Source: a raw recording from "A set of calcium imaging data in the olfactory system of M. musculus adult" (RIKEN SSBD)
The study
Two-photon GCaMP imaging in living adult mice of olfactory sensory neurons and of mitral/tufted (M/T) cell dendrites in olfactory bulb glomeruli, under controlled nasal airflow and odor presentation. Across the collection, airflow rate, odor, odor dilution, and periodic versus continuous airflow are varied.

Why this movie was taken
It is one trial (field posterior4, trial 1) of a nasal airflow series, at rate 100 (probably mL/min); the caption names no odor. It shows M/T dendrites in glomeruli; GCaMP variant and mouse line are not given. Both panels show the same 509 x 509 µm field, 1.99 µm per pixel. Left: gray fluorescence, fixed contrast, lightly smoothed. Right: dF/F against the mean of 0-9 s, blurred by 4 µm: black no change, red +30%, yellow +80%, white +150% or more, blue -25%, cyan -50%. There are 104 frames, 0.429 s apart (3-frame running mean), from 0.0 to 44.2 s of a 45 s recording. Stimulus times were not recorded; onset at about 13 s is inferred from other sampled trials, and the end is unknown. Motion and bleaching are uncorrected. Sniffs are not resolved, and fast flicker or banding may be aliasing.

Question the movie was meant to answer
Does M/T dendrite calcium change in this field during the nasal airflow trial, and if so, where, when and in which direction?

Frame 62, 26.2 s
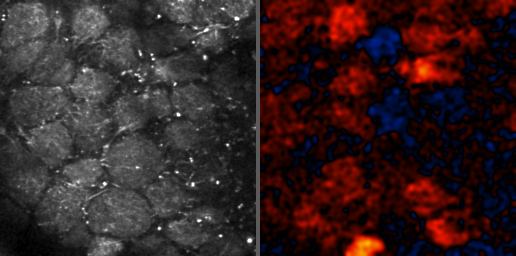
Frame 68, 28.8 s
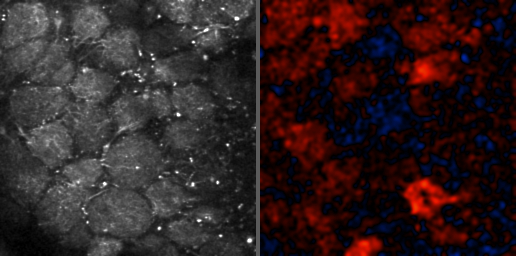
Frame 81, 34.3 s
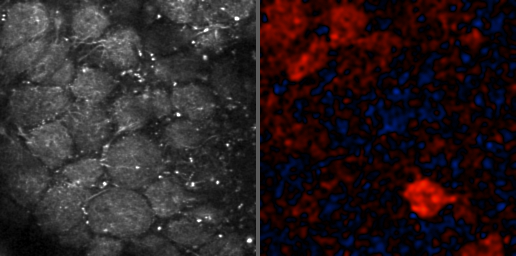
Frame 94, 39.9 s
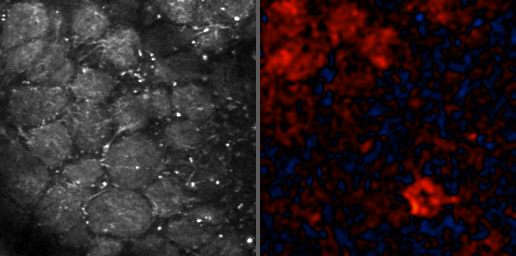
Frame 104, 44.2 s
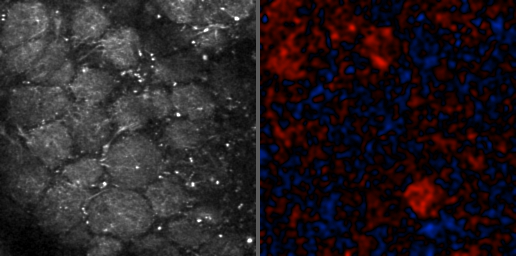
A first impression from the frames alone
Long-lasting ring-shaped calcium plateau with an independently switching core and process-like extensions. Frames show this glomerulus, suppressed at 15-18 s, climbing after 24 s and holding about +20-25% for over 12 s before easing. The small core is low at 28.8-30 s, fills at 34-38 s, empties at 39-42 s and refills by 44.2 s. A tapering extension on its right side repeatedly shares the signal, so labelled processes outside the rounded tuft may be active too. M/T dendrites of one glomerulus are usually co-driven (established knowledge), so a core and rim that separate suggest different cells or compartments, with a persistent depolarised state in the rim (inference).

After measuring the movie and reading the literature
Two branches in one glomerulus switch separately
In one recording of one relay ball in a mouse olfactory bulb, a forked branch and a short edge branch brighten and dim at different times for seconds each, before and after the inferred start of an air stimulus, so the apparent hole in the long-lasting bright ring is the forked branch being off.

What could not be tested comes first: there is one trial, no z-stack, no repeat and no tracing to cell bodies. Cell identity and mechanism are therefore inference, and everything below concerns one glomerulus.

The glomerulus right of the large oval is suppressed at 15-19 s (-11 to -13%), rises after about 24 s, holds near +30% until about 38 s and eases to about +20%. The large oval beside it is back at baseline, so this is not a field-wide change. The plateau is real.

The ring is misleading as anatomy. Subtracting 'core empty' from 'core full' frames yields a forked process. Four of five bouts repeat that shape well (leave-one-out r 0.75-0.89) and one, at 23-26 s, weakly (0.42). Some share a reference window, which inflates these values, but early and late maps with separate windows agree at r 0.84-0.88, against at most 0.41 elsewhere. Two bouts begin before the inferred stimulus, so the switching is not a property of the late plateau. The apparent zero of the off core is partly normalisation, because the baseline contains a bout; in raw units it is not darker than the rest (57 vs 50) and reaches 70 vs 49 when on.

A crescent at the lower-left edge has three clear bouts of its own. Bouts interleave, but the opposition weakens from -0.75 (frames 1-31) to -0.25 (frames 61-104), and surrogates give p 0.14. Separate timing is supported; taking turns is not established.

Lateral drift is at most about 0.3 px. Puncta within 60 px do not follow either branch (22 puncta, p 0.70 and 0.93), although 158 field-wide puncta were marginally high and one of four landmarks reached -0.37 early. Axial movement is thus unlikely but not excluded. The movie is single-plane, and its 1.3 s running mean cannot make 3-4 s bouts of repeated shape. In a survey of 20 glomeruli the target ranked first (0.89); three others reached 0.69-0.77 and were not followed up.

The best reading is separate labelled dendrites, probably of sister mitral/tufted cells, with their own slow active periods under a shared rise; two compartments of one cell remain possible. The nearest opened paper shows adjacent rat mitral cells bursting asynchronously over more than 100 s; sister cells are known to differ in odor responses. What is left is a branch-resolved, seconds-scale example in a single main-bulb glomerulus. The probable source paper was not readable.

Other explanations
1. Axial or local movement: about 0.07. For: no z data; early landmark correlation with the core as low as -0.37 in one of 4 (range -0.37 to +0.27); across 158 puncta mean |r| 0.229 vs surrogate 0.199 +/- 0.021, range -0.71 to +0.55 (marginally high). Against: the 22 puncta within 60 px give mean |r| 0.164 vs 0.179 +/- 0.029 (p 0.70) for the core and 0.132 vs 0.173 (p 0.93) for the crescent, with 3-5% of the amplitude; injecting 20% of core amplitude in all 158 puncta gave mean r +0.34 against an observed -0.15. Movement confined to these branches is not excluded.
2. Two compartments of one M/T cell, or another labelled cell type: about 0.20. Nothing here separates this from sister cells.
3. Vessel shadow or vasomotion: about 0.02. For: roughly 10 s recurrence (autocorrelation 10.3 s, but only 0.31 and 0.55). Against: the on state is brighter than surrounding tuft (70 vs 49 units) and branched.
4. Noise, averaging, projection or display: about 0.01. The movie is single-plane, not a projection. A 3-frame running mean (about 1.3 s) smooths edges but cannot create 3-4 s bouts of repeated shape; the whole trial bar 0.8 s is shown; bouts are visible in gray frames.
5. True alternation by mutual inhibition, as an add-on: about 0.08. For: bouts interleave; r -0.76 in frames 32-60. Against: r -0.25 late; surrogate p 0.14; circular-shift fraction 0.08.

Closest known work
NEAREST: PMC4254087 (opened, passages read): rat mitral cells in vivo fire in long asynchronous bursts even in pairs on one electrode, and intrinsic bistability is cited. Same: neighbouring cells take separate slow turns. Differs: bursts over 100 s, urethane, spikes, no shared glomerulus shown. What is left as new here: seconds-long separate switching of two branches imaged inside one main-bulb glomerulus, n=1.
PMC5890244 (opened): sister M72 cells have diverse odor responses in awake mice; odor-evoked and sniff-scale spikes.
PMC7244196 (opened): infra-slow calcium rhythms in accessory bulb mitral dendrites, glomerulus-specific, with correlated subsets; accessory bulb, not branch-resolved.
PMC8982644 (opened): intrinsic mitral bursts and silent periods in rat slices.
PMC13116878 (opened): elements within a glomerulus have similar basal calcium, stressing functional unity, which is opposite in emphasis.
PMC8059884 (opened): glutamate and calcium match in one glomerulus, glomerular averages.
PMC3610170 (opened): M/T glomerular dynamics, anesthetized versus awake.
PMC6597857 and PMC6175855: abstracts only, not opened.

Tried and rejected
A scikit-image registration call failed; replaced by gradient registration, which returned 0.53/0.31 for a 0.5/0.3 px test shift. Disc and ring ROIs mixed the branches; replaced by contrast masks. The first crescent mask used core-bout frames as 'off'; redefined, the overall opposition changed from -0.49 to -0.46. The first puncta test (158 puncta) was marginal; a local one (22 puncta) was null. Stable antiphase coupling: tested, not established. NMF showed the two branches but was not used as proof. Seven other slow structures and 20 glomeruli were surveyed; no second alternating pair was established, and the 3 other high-scoring glomeruli were not followed up.

